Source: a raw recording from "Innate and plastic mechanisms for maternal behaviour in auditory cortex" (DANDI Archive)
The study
Mouse pups away from the nest emit ultrasonic distress calls, and virgin females can learn to retrieve them while co-housed with a mother and litter. The authors imaged calcium in excitatory or inhibitory neurons of female auditory cortex during tones, recorded pup calls and calls morphed in tempo, to ask how much sensitivity to pup calls is innate and how experience and oxytocin shape it.

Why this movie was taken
It is one of many recordings across mice and stages of co-housing, not chosen for what it shows; it may be uneventful. Mouse NV21 (C57BL/6), a co-housed virgin, was imaged in vivo 24 h after first retrieving pups. Calls with changed intervals between syllables were played; the session label includes '51f', listed as a prototypical call, but which version played when is unknown because sound times are not stored. One grey panel: two-photon imaging of a calcium indicator (type not recorded) in excitatory neurons; a cell brightens as calcium rises with firing. About 0.26 s per frame, 59 s, an excerpt (raw frames 211-444 of 1220). Running mean of 3 frames (0.8 s), light smoothing, fixed contrast, gamma 0.7; no motion or bleaching correction. Scale not recorded; the view may be rotated or mirrored.

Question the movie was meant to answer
Which excitatory neurons change in brightness while tempo-morphed pup calls are played, when, and how strongly?

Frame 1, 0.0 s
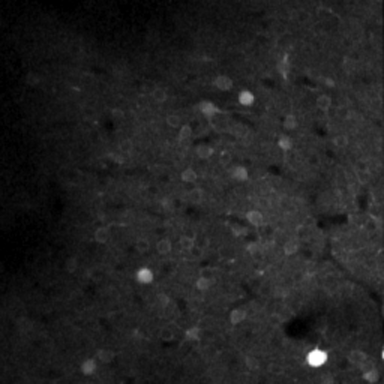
These are excitatory neurons of a virgin female's auditory cortex, a day after she first retrieved pups. They are probably upper-layer pyramidal cells, which receive sound-driven input from thalamus and neighbouring cortex. When such a cell spikes, voltage-gated channels admit calcium, the indicator binds it and the soma brightens; extrusion and buffering then dim it over about a second or more. The signal therefore reports bursts of firing better than single syllables of a call. The experiment changes the intervals between syllables to ask whether these neurons respond only near the natural pup-call tempo or, after maternal experience, over a wider range.

At this moment most of the population looks quiet. Many somata are faint rings, with indicator in the cytoplasm around a dark nucleus, set in a weak haze of dendrites and axons. Blood vessels exclude the indicator and leave dark gaps. A few cells are much brighter and evenly filled, one of them beside a large dark gap saturating. Their nuclei seem to contain indicator, which in other preparations often marks overexpression or poor health, so brightness alone does not show firing. One moderately bright cell shows its tapering dendrites. Only changes from this baseline can reveal activity.

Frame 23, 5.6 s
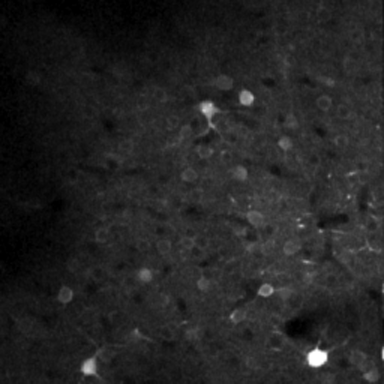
Single neurons and small sets fire in turn against a quiet background. The cell with tapering dendrites leads: by 1.8 s its soma and branches brighten together, probably because a burst of spikes travels back into the dendrites and opens calcium channels there. Two cells with short radiating processes near the lower edge light up with it, so it does not fire alone. Its finer branches then fade while the soma stays raised, as expected where thin processes, with more membrane per volume, clear calcium faster.

The saturated cell shows brighter dendrites from about 3.8 s, suggesting activity its soma cannot reveal. By 4.6 s another cell near the lower edge lights up with its dendrites, as does a ring-shaped soma above the large gap. By 5.6 s a ring-shaped cell toward the left and scattered neurite fragments by the right-hand vessels join, the latter probably processes of neurons outside the plane.

One evenly filled cell dims and then rebounds, and another fades steadily, so their brightness was partly activity. The staggered timing could be sound-driven or spontaneous; without sound times, neither is shown.

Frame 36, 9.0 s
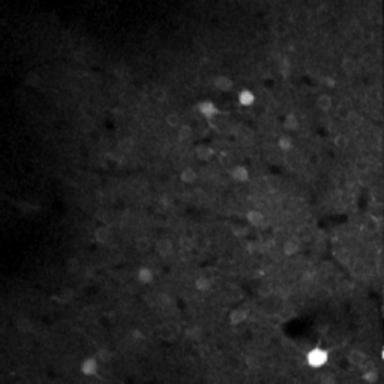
Most of the recent activity now subsides, as the active neurons probably fire less and pumps and exchangers clear their calcium. The scattered neurite fragments go first: most have faded by 6.1 s and nearly all by 7.2 s, while neighbouring somata stay in view, which argues against a large loss of focus. The two ring-shaped cells follow, sinking into the background by about 8.4 to 9.0 s. The two cells with visible dendrites also dim, but their somata remain raised, consistent with slower clearance from the larger cell body or some continued firing.

Two cells depart from this trend. The evenly filled cell beside the tapering-dendrite neuron keeps brightening to about 7 s, loses about a quarter of its signal by 8.7 s and then steadies; ongoing spikes, or slow calcium handling in a heavily labelled cell, could explain why it clears so little. The saturated cell's dendrites flare at 6.7 to 7.2 s and fade by 9.0 s, suggesting another burst. So the decline is broad but not synchronous, and its relation to a call's end is unknown.

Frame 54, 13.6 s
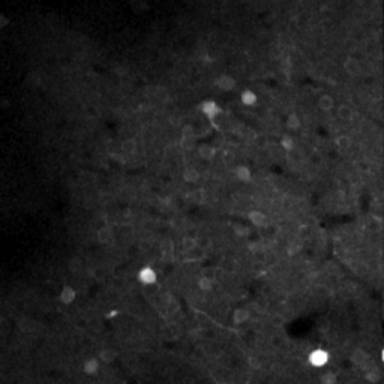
A second group of neurons now fires while the earlier one keeps quieting. The evenly filled cell left of the saturated neuron, steady until about 10.5 s, begins to brighten by 11.3 s, climbs by 12.0 s, pauses, then rises again to a high level at 13.6 s. This stepwise rise suggests repeated bursts adding calcium faster than it is cleared. A long thin neurite that runs away from this soma lights up at 13.6 s with the last step, so it is probably one of the cell's own dendrites loading in the same burst. The ring-shaped cell toward the left that fired at 5.6 s re-emerges by 12.8 s and peaks near 13.3 s. A compact bright spot also appears close by and cannot be traced to a soma.

The tapering-dendrite neuron rekindles mildly at 13.6 s in soma and lower dendrite together, consistent with a small new burst. Its evenly filled neighbour instead dims, as does the lower-edge cell. Neurites beside the right-hand vessels flare briefly around 11.3 s. A slight tissue shift may explain changes in the faintest rings, but hardly these opposite changes in brighter cells.

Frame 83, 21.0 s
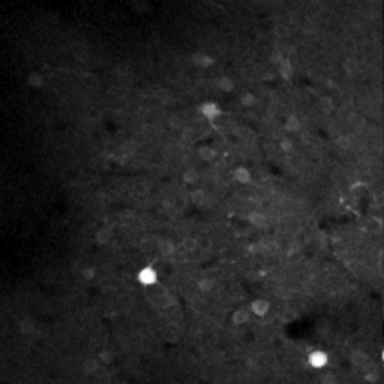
Individual neurons keep firing in brief episodes, while the evenly filled cell left of the saturated neuron builds up calcium. That cell eases slightly by 16.1 s, then climbs until its soma saturates from about 19 s and a proximal dendrite shows at 21.0 s. Repeated bursts probably outpace its clearance.

A large lower-centre soma, indistinguishable from its surroundings before, flares at 17.4 s and falls with a time constant near 1 s, as calcium does after one short burst. A ring-shaped cell to its left, a branched neurite farther up and a small soma toward the left flare with it, so this set may share input. The tapering-dendrite neuron is not part of it: its branches light up together only at 19.7 s, then fade by 21.0 s as its soma stays raised. A ring-shaped cell near the large gap, not the one active at 5.6 s, brightens from about 18.2 s to a peak near 20.7 s, its nucleus still dark. Curved neurites flare beside the right-hand vessels. The tapering-dendrite neuron's neighbour sinks close to background.

The left ring-shaped cell fades over about a second after 13.3 s, and that small soma nearby first flashes at 14.6 s. Both look like calcium transients, but faint upper cells that swap at 21.0 s show that focus also shifts.

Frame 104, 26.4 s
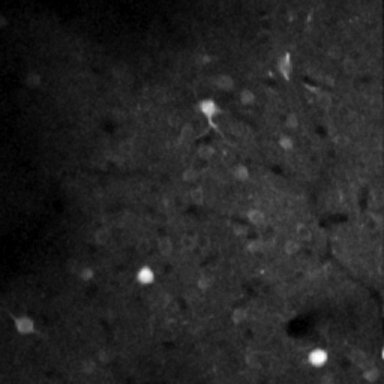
Several widely separated neurons fire within about two seconds of each other, after a short lull. The ring-shaped cell near the large gap loses most of its calcium signal by 22.0 s, and the curved neurites beside the right-hand vessels fade by 22.8 s. At 24.3 to 24.6 s the large lower-centre soma and the branched neurite that flared together at 17.4 s do so again, more weakly. At 24.6 s the tapering-dendrite neuron lights up both lower branches, its strongest dendritic episode since 19.7 s; by 26.4 s they fade while its soma brightens again. A spindle-shaped upper cell brightens steeply from 24.6 s to a peak at 25.3 s, and a faint cell near the left edge rises abruptly between 24.6 and 25.6 s, showing two processes, and remains raised.

Shared input, from sound or brain state, could explain this clustering, but so could chance. Scattered neurites sharpening at 24.6 s suggest some focus shift, though steady neighbours make real firing likelier in these cells. The evenly filled cell left of the saturated neuron shows calcium in a long, thin process, probably the dendrite seen at 13.6 s, at 22.0 s; by 26.4 s its soma eases slightly, so its build-up has probably stopped.

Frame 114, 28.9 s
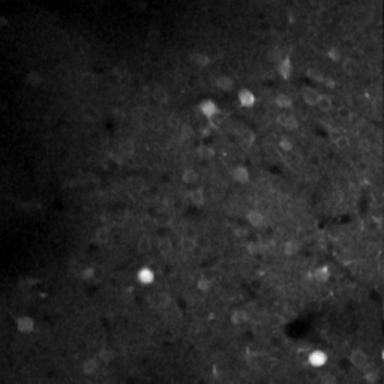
The evenly filled neighbour of the tapering-dendrite neuron fires again, probably in a sustained burst. Its soma starts to rise near 27.6 s, is clearly raised by 28.2 s and is still brightening at 28.9 s. The tapering-dendrite neuron does the opposite: its soma climbs by more than half between 25.9 and 26.9 s, to its highest level yet, then loses half of that by 28.9 s. Its branches stay faint during the climb and the tissue jumps sideways in the same second, so focus may add to a real burst.

Two heavily filled cells meanwhile unload: the saturated cell no longer saturates by 27.9 s, and the round cell to its left keeps dimming, probably as their long trains of spikes slow.

Around 28.2 s a wider group appears almost at once: several ring-shaped somata in the upper right, a cell with a bright patch above the large gap, and long neurites beside the saturated neuron. Shared input could recruit them together, but a small focus shift could also bring them into view, since many are quiet-looking rings with dark nuclei. The neighbour's continued climb is better evidence of firing. The neurites mostly fade by 28.9 s. The spindle-shaped and left-edge cells dim, so their earlier episodes are probably ending.

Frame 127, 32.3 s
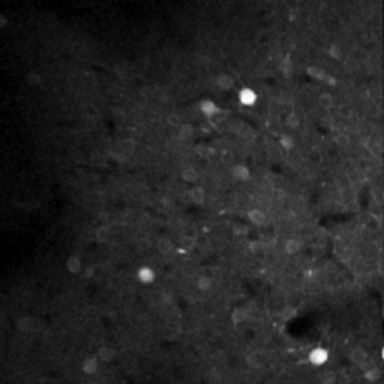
The tapering-dendrite neuron's neighbour keeps accumulating calcium, so its burst outlasts everything around it. Its soma is strongly bright by 29.4 s and near saturation by 32.3 s, more than four seconds after the rise began; repeated spikes probably add calcium faster than pumps remove it. At 29.4 to 30.0 s its rim outshines its centre, suggesting that cytoplasmic calcium leads and the nucleus fills later by diffusion, though a small focus shift could also do this. The tapering-dendrite neuron stays low, still out of step, and the round, evenly filled cell loses about another third of its signal.

The wider group seen at 28.2 s was transient. Most upper-right rings and the bright-patched cell fade by about 30.7 s, and the spindle-shaped and left-edge cells sink toward background. From 31.2 s, three aligned spots brighten, peaking near 31.7 s; they may be stretches of one active neurite crossing the plane. The saturated cell's dendrites reappear by 31.7 s while its soma, about a quarter dimmer since 25 s, turns upward again, so dendrites and soma together suggest a new burst. A faint new soma near the left cells hints at tissue movement too.

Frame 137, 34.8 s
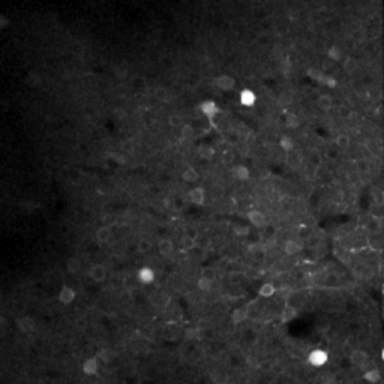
The ring-shaped neuron above the large gap, active at 4.6 to 5.6 s, fires again abruptly: barely visible at 34.3 s, it stands out by 34.8 s with thin processes that appear to leave its soma on both sides. Such a fast rise suggests a burst of spikes. Its nucleus stays dark, as expected of cytoplasmic indicator in a cell whose brightness reports activity well. Over the same half second the ring-shaped cell toward the left and several neurites beside the right-hand vessels flare. These also lit with this neuron near 5.6 s, so the same set returns. The tapering-dendrite neuron lights its lower branches again too. Shared input could recruit the set twice, but many faint rings also sharpen after about 34.1 s, so a return to the same focal plane probably adds to the apparent group.

Before this, activity is sparse. A cell bordering the large gap brightens with nearby processes around 32.8 to 34.0 s, as the tissue jumps sideways, and fades by 34.8 s; one upper-right neurite flares from 33.5 to 34.3 s. The tapering-dendrite neuron's neighbour stays near saturation, so its calcium has not yet cleared. The once-saturated cell brightens again with it.

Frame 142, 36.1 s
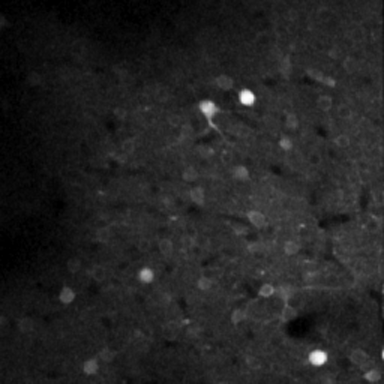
The tapering-dendrite neuron carries on with its burst while most of the group that appeared around it fades. Both lower branches are clearest at about 35.1 to 35.6 s, the left one reaching well away from the soma. By 36.1 s they retreat toward their bases while the soma is still brightening, repeating this cell's pattern of faster dendritic clearance. Its neighbour stays near saturation, so both are now bright together, though their rises began seconds apart.

The ring-shaped neuron above the large gap peaks near 35.1 s, then dims by 36.1 s with a time constant of about 1.6 s, consistent with a short burst followed by calcium extrusion. The neurites beside the right-hand vessels fade from 35.3 s and are nearly gone by 36.1 s. Many faint rings blur away too, and the left ring-shaped cell changes from angular to round, so a focus shift probably contributes. As the ring-shaped neuron fades, the processes nearby seem to join a hazy patch and cells bordering the gap, so not all of them need be its own.

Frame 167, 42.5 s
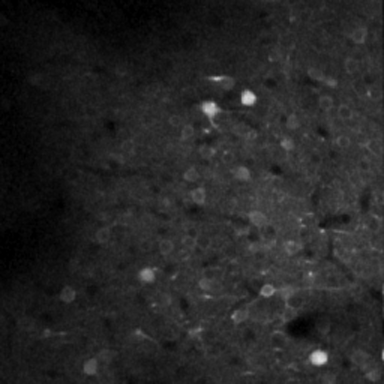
The tapering-dendrite neuron fires again, probably in a longer train of spikes. Both lower branches refill with calcium by 37.1 s and stay bright to 39.4 s, so their retreat at 36.1 s was only a pause. The branches then shorten while the soma remains raised, again clearing first. Its neighbour holds near saturation to about 39 s, then loses about a quarter of its signal by 42.5 s, suggesting that its firing is at last slowing. The saturated cell and the round cell to its left also keep unloading. A spot and a thin neurite in the right-centre brighten around 38.1 to 39.4 s and fade.

At 42.5 s a familiar set lights up almost together: the ring-shaped neuron above the large gap, which had faded by 39.4 s, the ring-shaped cell toward the left, neurites beside the right-hand vessels and cells with short processes near the lower edge. Much of this set was active near 5.6 and 35 s. A bright fragment above the tapering-dendrite neuron joins it. Shared input could excite the same neurons repeatedly, but quiet-looking rings return to a similar appearance each time, so tissue movement back to one plane probably contributes. How much of each flare is firing cannot be separated here.

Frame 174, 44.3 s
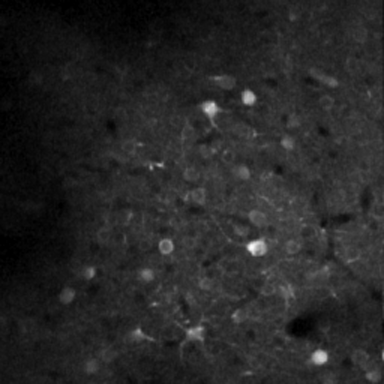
Another set of neurons becomes active as the plane also shifts, and it resembles the one that flared at 17.4 s. The large lower-centre soma seen then emerges at 43.5 s, one side first, and nears saturation by 44.3 s with a thin process, rising higher than before. The ring-shaped cell to its left, a faint ring at 42.5 s, brightens in place by 44.0 s and more by 44.3 s while nearby rings stay dim; its nucleus remains dark, as expected if a burst has just loaded the cytoplasm. The short branched neurite farther up flares from 43.8 s, again in step with the large soma. Firing at the same positions twice makes real, possibly shared, excitation likelier than movement alone.

The lower fragments resolve into a soma with radiating processes, which also lit at 1.8 s; firing and a move of the plane onto the cell body could both contribute. Upper-right rings and the ring-shaped neuron above the large gap fade, the latter at a rate that calcium clearance or focus could produce. The tapering-dendrite neuron stays raised.

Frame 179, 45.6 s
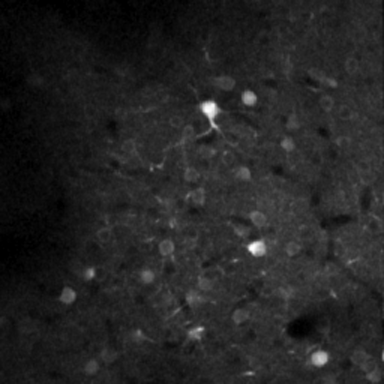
The tapering-dendrite neuron fires what is probably a strong new burst, loading its soma and dendrites with calcium. Its soma brightens sharply between 44.8 and 45.1 s and then stays near saturation. Both lower branches light up with it and fine processes appear above the soma, as expected if spikes spread back through the dendritic tree. Its neighbour keeps its slow decline, so focus alone hardly explains this.

By 45.1 to 45.3 s the left branch can be followed almost to the branched neurite that flared from 43.8 s, but that neurite probably belongs to another neuron. It dims as the tapering-dendrite neuron brightens, it flared at 17.4 s when this neuron's branches were faint, and it stayed dark during its strong dendritic episodes near 2, 19.7 and 35 to 39 s. A crossing axon or dendrite fits better.

A small soma toward the left, which also flared at 14.6 and 17.4 s, peaks near 44.8 s. The lower-centre ring cell loses about half its signal by 45.1 s, consistent with a short burst being cleared, then steadies. The larger soma to its right stays near saturation as its thin process fades. The lower cell loses its radiating processes, perhaps partly through tissue movement.

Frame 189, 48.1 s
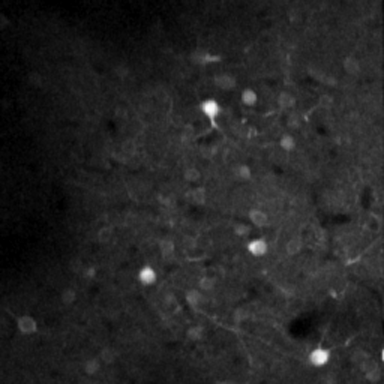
The round, evenly filled cell below and left of the lower-centre ring cell probably fires a strong burst, its first large one since its long decline. Nearly constant to 47.4 s and only slightly brighter at 47.6 s, its soma is near saturation by 48.1 s without growing. A long branching neurite in the lower centre lights with it, in the place of the process it showed at 13.6 and 22.0 s, so this is probably its own dendrite. Over the same half second the cell beside the large gap, which had faded to less than half of its saturated level, brightens by more than half and shows two processes, consistent with spikes loading its soma and dendrites. At the far left the cell that fired at 25.6 s reappears as two somata near it fade. Shared input could recruit these cells, but tissue moves too. The steadiness of the tapering-dendrite neuron's neighbour favours firing without excluding movement.

The tapering-dendrite neuron stays near saturation, at its highest levels so far, while its finer left branch fades by 46.3 s and its proximal branches shorten by 48.1 s, again probably clearing calcium sooner than the soma.

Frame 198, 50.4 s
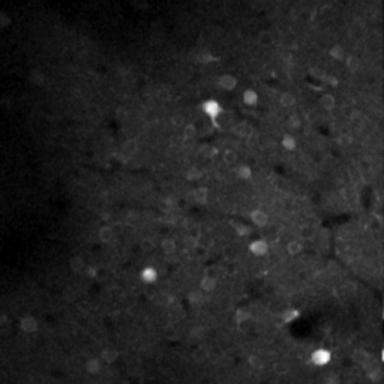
Recent bursts now wind down on separate schedules, and one neuron bordering the large gap appears abruptly. The round, evenly filled cell dims first, from about 48.4 s to a low near 49.9 s, and is already recovering at 50.4 s. The larger soma to its right holds until about 49.2 s, then loses over a third of its signal by 50.4 s. Both probably fire less and are clearing calcium, although a focus change could make part of the drop. The two processes of the cell beside the large gap fade by 49.7 s while its soma stays bright, again consistent with faster clearance from thin branches.

The cell at the gap's edge, seen before around 33 s, is not visible at 49.2 s and stands out by 49.7 s, its brightest patch facing the gap. Both appearances come with a sideways jump of the tissue, so movement may have brought it into the plane. Yet the jump is largely over by about 50 s while the cell's signal goes on falling smoothly, as calcium does after a burst, so firing is at least as likely. The long lower-centre neurite and the neurites by the right-hand vessels vanish by about 49.2 s. The tapering-dendrite neuron stays bright but begins to ease, with only its proximal lower dendrite clear.

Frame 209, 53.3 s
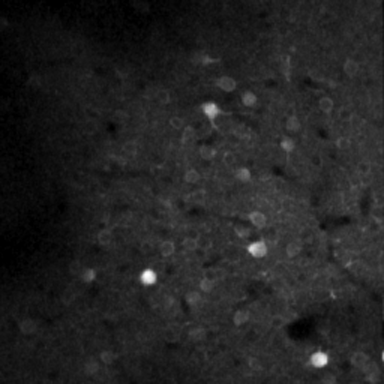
The round, evenly filled cell and the larger soma to its right now clearly diverge, so they need not share a drive. The round cell refills with calcium by 50.9 to 51.5 s and stays near saturation, probably through renewed spiking. The larger soma falls to a low near 51.2 s and hovers there to about 52.7 s, then more than doubles by 53.3 s while the ring-shaped cell just to its left barely changes. That local jump makes a new burst likelier than a focus shift. The small soma toward the left, which flared with it before, also begins to brighten at 53.3 s.

The tapering-dendrite neuron finally unloads: its soma falls from near saturation, mostly by 51.5 s, and its lower dendrite weakens, as expected if its long train slows and calcium is pumped out. Its neighbour also eases.

The cell at the gap's edge fades smoothly by 52.7 s, halving in about a second, which suits calcium clearance after a burst better than a plane that jumps. A long curved neurite near the gap is visible only around 52.2 to 52.7 s; this could be brief activity, but slight tissue displacement leaves focus change equally plausible.

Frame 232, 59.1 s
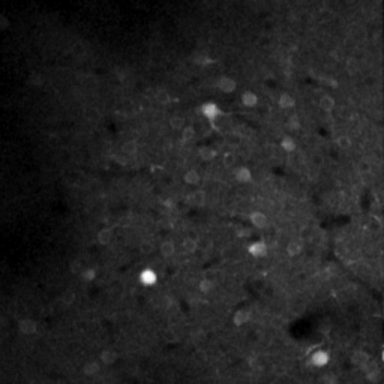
A small central neuron, near background at 54.3 s, probably fires a burst: at 55.3 s its soma and a long leftward process light up together, and the soma peaks near 55.7 s. The process is mostly gone by about 56.5 s, while the soma declines with a time constant near 1.7 s. This again fits faster clearance from thin branches, though its change from pointed to rounder suggests some focus shift.

The tapering-dendrite neuron then refires. Both lower branches fill with calcium at 56.3 s, then retract toward the soma by 59.1 s, so its unloading at 53.3 s was only a pause. The large lower-centre soma peaks again near 53.8 s together with the branched neurite and the small soma toward the left, dims to about 57 s and partly recovers as the neurite brightens once more.

The round cell saturates from about 54.5 s and then eases slightly. Long neurites below it flare at 54.3 to 55.3 s and mostly vanish by 56.3 s; one repeats the process seen with its bursts at 13.6, 22.0 and 48.1 s, so it is probably this cell's dendrite. Activity thus remains sparse and staggered to the end, with some sets recurring; without sound times, none of it can be tied to call tempo.

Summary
Excitatory neurons of auditory cortex admit calcium when they spike, then buffer and extrude it, so brightness tracks bursts over seconds. Here activity is sparse and staggered, and some small sets recur. The tapering-dendrite neuron fires repeatedly (about 2, 19.7, 24.6, 34.8–39.4, 45–49 and 56.5 s, weakly at 13.6 s); its branches usually fade before its soma, probably because thin processes clear calcium faster. Its evenly filled neighbour peaks near 7 s, is near background at 21.0 s, rises from 27.6 s, is near saturation from about 32 to 39 s and then falls steadily. The round, evenly filled cell left of the saturated neuron, also described as below the lower-centre ring cell, saturates near 19–25 s, is dim at 45.6 s and is bright again from 48.1 s to the end, with one dendrite lighting at several of its bursts. The saturated cell itself leaves saturation by 27.9 s, falls to less than half and rebounds at 48 s. The large lower-centre soma flares at 17.4 s, weakly at 24.5 s, strongly from 43.5 s and again at 53.5 s. Most ring-shaped cells stay dim. Groups appearing together near 28, 34.8 and 42.5 s remain ambiguous: their best members decay over one to two seconds as calcium does, but tissue movement probably brings quiet cells into focus too.

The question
Partly. The movie shows which neurons change and when, but not whether calls drive them. The clearest are the tapering-dendrite neuron (roughly fivefold above its surroundings, strongest at 46.5–49.5 s), its neighbour (compare 21.0 and 34.8 s), the round cell (21.0, 45.6 and 55.5 s) and the large lower-centre soma (compare 34.8 and 44.5 s). The last three go from near background or dim to near saturation. Brief bursts are likely in the ring-shaped cell near 20.7 s, the spindle-shaped cell at 25.3 s and the small central neuron at 55.7 s. Strength is only approximate: clipping, gamma and averaging limit true amplitudes. Without sound times, responses to tempo, and any effect of maternal experience, cannot be judged.

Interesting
1. Evenly filled cells undergo large, slow calcium swings, so they are not simply inert, unhealthy cells; the quiet field keeps its brightness, so bleaching does not explain the falls. A second recording of the same field shows slow swings in these cells too. In mouse somatosensory cortex, nucleus-filled neurons with such indicators respond less and behave abnormally [PMC9699699]. They could fire in long trains, or heavy indicator loading could slow their signals. I am confident of the swings, not the cause. Cell-attached recording during imaging, and comparison with weakly labelled cells, would separate these.

2. The tapering-dendrite neuron and its close neighbour often change out of step. They may receive different inputs, or one may simply report calcium more slowly. Confidence is moderate for the mismatch and low for the input difference. Motion-corrected traces over many sound-aligned trials would test it, with silent trials to reveal spontaneous firing.

3. Two sets of cells return. The large lower-centre soma, the branched neurite and a small soma toward the left flare together near 17.4, 24.5, 44.3 and 53.8 s. The ring-shaped neuron above the gap, a ring-shaped cell toward the left and neurites by the right-hand vessels do so near 5.6, 35 and 42.5–43.8 s. They may be groups with shared input, perhaps a repeated sound. Confidence is moderate for recurrence and low for its cause, because for the second set the quiet background also returns to a similar appearance, as if the same plane came back. The branched neurite is probably not the tapering-dendrite neuron's, since it is dark during most of that cell's dendritic episodes. Sound-aligned trials with fast volumetric imaging would separate shared drive from movement.

